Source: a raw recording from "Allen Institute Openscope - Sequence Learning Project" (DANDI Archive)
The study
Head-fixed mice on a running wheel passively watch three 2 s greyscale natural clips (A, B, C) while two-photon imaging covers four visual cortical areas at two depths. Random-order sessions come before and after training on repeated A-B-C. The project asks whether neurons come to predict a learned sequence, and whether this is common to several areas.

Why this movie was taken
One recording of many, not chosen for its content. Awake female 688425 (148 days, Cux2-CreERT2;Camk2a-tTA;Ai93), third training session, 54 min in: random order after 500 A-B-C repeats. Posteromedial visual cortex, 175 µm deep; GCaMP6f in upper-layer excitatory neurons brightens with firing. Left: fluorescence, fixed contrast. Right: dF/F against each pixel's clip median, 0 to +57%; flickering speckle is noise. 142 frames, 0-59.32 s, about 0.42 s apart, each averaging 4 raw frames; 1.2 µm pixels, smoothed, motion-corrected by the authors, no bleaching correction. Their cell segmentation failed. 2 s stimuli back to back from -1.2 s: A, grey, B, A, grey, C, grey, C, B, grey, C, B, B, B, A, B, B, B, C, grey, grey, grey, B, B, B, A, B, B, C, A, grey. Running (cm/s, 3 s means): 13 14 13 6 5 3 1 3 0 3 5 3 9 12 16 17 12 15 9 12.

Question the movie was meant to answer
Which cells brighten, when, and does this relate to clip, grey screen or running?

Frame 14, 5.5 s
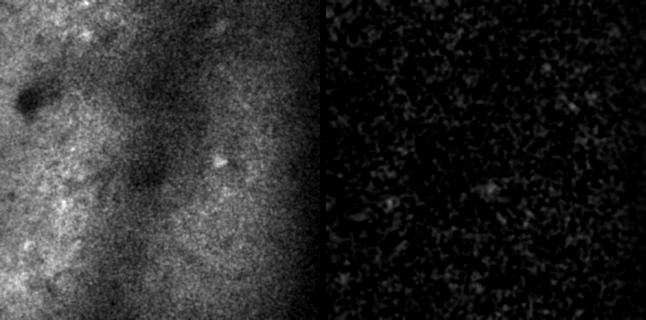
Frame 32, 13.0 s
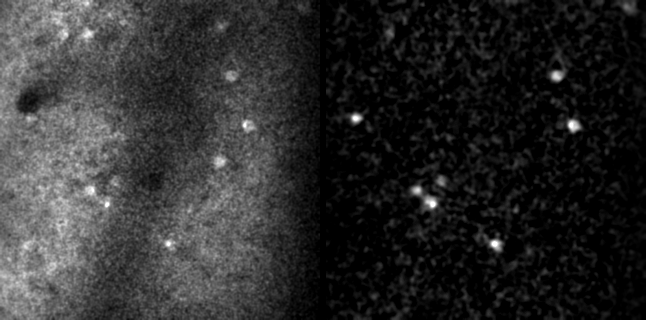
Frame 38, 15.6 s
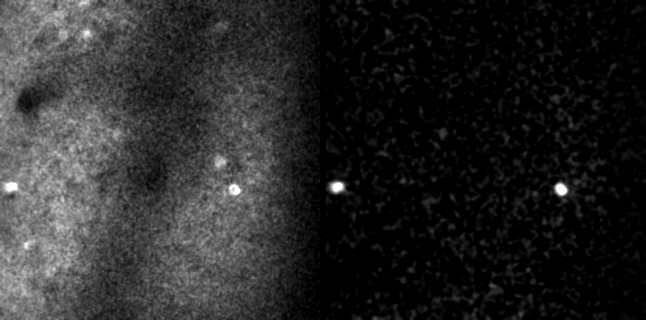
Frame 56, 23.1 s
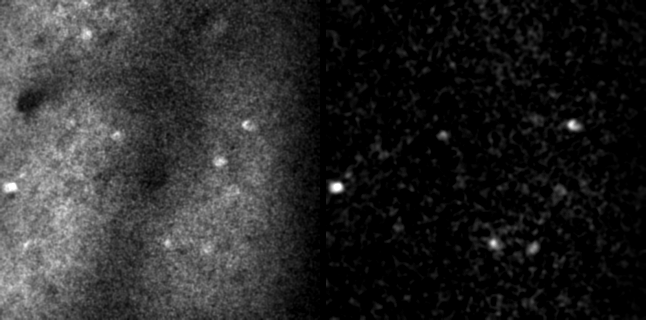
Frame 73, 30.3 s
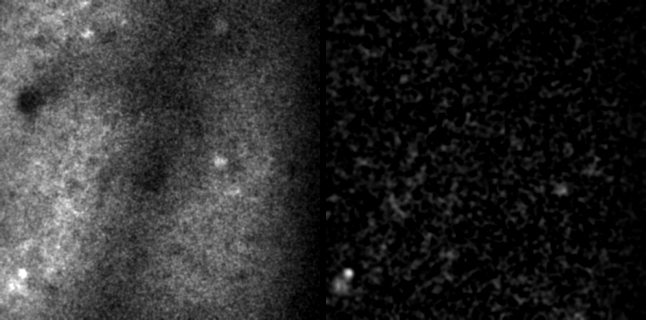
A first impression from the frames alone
The tail of the B relay survives in the first B of the pair block, so only part of the sequence was swapped. Seen: at 16.8 s, as the first pair-dominated B ends, the corner cell and an inner-column cell brighten, the top-edge cell shows a truncated signal, and the crescent cell is faintly up. The same places brighten at the end of other Bs (4.6-5.0, 44.6-45.0, 46.7-47.1, 48.8 s; the top-edge cell also at 54.7 s). At 26.9 s, the end of the third B in a row, most of them are absent. The notes treat the two sets as alternatives. Inference: the early and middle steps were exchanged while the end step persisted at least once, which is hard to explain by a global gating or plane shift, and would fit a change of gaze that affects only some receptive fields or some moments of the clip.

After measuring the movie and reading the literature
A film clip's ending can outlast changed openings
In one mouse's visual cortex, a repeated 2-second film clip lost its usual opening activity on five showings in a row; cells marking the end of the clip still fired clearly on the first and last of these five but were nearly silent on the three between, and the cause is unknown.

Limits first. The cause is untested: no eye or pupil data were available. The event is one episode in one mouse, with two informative edge trials, and groups were defined after looking. Several measurements went against my first reading; they are given below.

The first reader said that when clip B began to recruit a bright 'pair' of cells instead of its usual relay, the end-of-B cells still fired at 16.8 s. Two of the four named places are right: the top-edge and corner cells fire within their ordinary range (z 6.0 and 8.4) and are silent in the next three Bs (z at most 1.6). They do not respond at 16 non-B stimuli. The other two spots are neighbouring cells, and several late places stay silent at 14.8.

The needed independent test uses end-of-B maps from two earlier sessions of the same field, with pair cells masked and the two edge cells outside the crop. They match this movie at 14.8 s (r 0.25, 0.18) and 28.8 s (0.32, 0.26) within the range of the eight ordinary Bs (0.12-0.32), but only weakly in the three Bs between (0.04-0.08; non-B maximum 0.02). This movie's own template gives a weaker 14.8 result (0.16, or 0.07 without the edge cells). The relay's early and mid templates are at null in all five. So the ending was retained in 2 of 5 altered trials. The last edge trial has only one pair cell and could be a missed opening rather than a swap.

Do other days show the same? The stable ending does: 10 of 10 Bs. The pair opening does not hold as a population pattern: 6 of 10 early, 3 of 10 once two cells are masked. In one other session two relay places respond to B together with the right pair cell, so the sets are not intrinsically exclusive. I withdraw the idea that the pair opening is this mouse's usual one.

Why? No rigid motion; a weak structural difference leaves a small focus change possible. Running speed alone does not separate the trials. C also changes cells, A does not clearly. Gaze fits but is inference.

Averaging four raw frames blurs timing to about 0.4 s and puts the 16.8 s frame across the B-grey boundary; it cannot choose which cells fire. The result holds when frame times shift by 0.2 s, weakest 0.09.

The nearest opened paper is PMC8397750: movie episodes in V1 vary separately over weeks. PMC9481246 ties repeat similarity to state. What remains new is a small PM example of a lost opening with a kept ending within a minute.

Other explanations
1. Arousal/locomotion. For: block at 0-3 cm/s. Against: Bs at 30.8 and 32.8 s (3-5 cm/s) are ordinary; pair cells fire in other sessions during running (metadata). Pupil not available. 30%.
2. Focal-plane change. For: weak reproducible structural difference in inactive pixels, block against rest (split-half r 0.18; control window 0.08), and slightly lower window-to-window structural correlation between about 6-27 s and later windows. Against: steady static cell (ratio 1.42-1.46), structural correlation 0.896 in both, ending back at 14.8 and 28.8. Not excluded; 10%.
3. Grey-onset or generic offset response: group means at 16 non-B stimuli stay at or below 0.45 (0.77 for the column pair). Rejected for top, corner and column; possible for (227,71).
4. Wrong cells at 16.8 s: true for 2 of 4 named places.
5. Whole relay weakly mixed in at the edges: early and mid are at null in 2 of 2 edge trials, but ordinary early match is itself variable (down to 0.09), so a weak or missed opening on a trial is not excluded. At 28.8 this may be simply a missed opening rather than a swap. 25%.
6. Sequence learning: late template and pair cells are already present in the pre-training session, so learning is not needed for them.

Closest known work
- PMC8397750 (opened by keyword), nearest: mouse V1 movie responses come in brief episodes; different episodes vary in different patterns across weeks. Same: parts of a clip vary separately. Differs: V1, weeks, within-cell gain. Left as new: a changed opening with a retained ending on single trials within a minute, in PM, in one mouse.
- PMC9481246 (opened by keyword): similarity of movie repeats depends on behavioural state; pupil-centre shifts examined. No kept-ending case in the passages read.
- PMC8397766 (opened by keyword): V1 movie drift over weeks, not explained by eye movements; speaks against assuming gaze.
- PMC10506534 (opened by keyword): saccade-responsive cells are common in PM; makes gaze plausible only.
- PMC10619982 (opened by keyword): movie tuning persists across running and pupil states.
- PMC12685297 (abstract only): differing ensembles to repeated sounds.

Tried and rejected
- Rigid motion: at most 0.2 px; repeated frames: none (minimum difference 8.6), a check. Saturation: under 0.04% of pixels in either panel; pair-cell peaks clip at display white, so their size is not measured.
- Grey-onset response: rejected for top, corner and column cells.
- My own claim that the pair opening is general on other days: rejected as a population claim, since masking two cells leaves 3 of 10 early.
- Carried only by edge cells: main template with them masked leaves 0.07 at 14.8 (against), but independent templates without them give 0.18-0.25 (for).
- Carried by residual pair-cell glow: rejected by masking; without masking, block trials looked falsely raised (0.06-0.19; 0.04-0.08 masked).
- Misregistration between sessions: shifted-map null maximum 0.12 against 0.40 and 0.43.
- Cannot be run: eye position, pupil, raw frames, more of the session.
- Processing: each frame averages 4 raw frames (0.42 s), so order within about 0.4 s is unreliable and the 16.8 s frame straddles B and grey. The clip-median dF/F cannot create it, since traces come from the left panel with local background removed. A 59 s excerpt gives only five altered Bs.

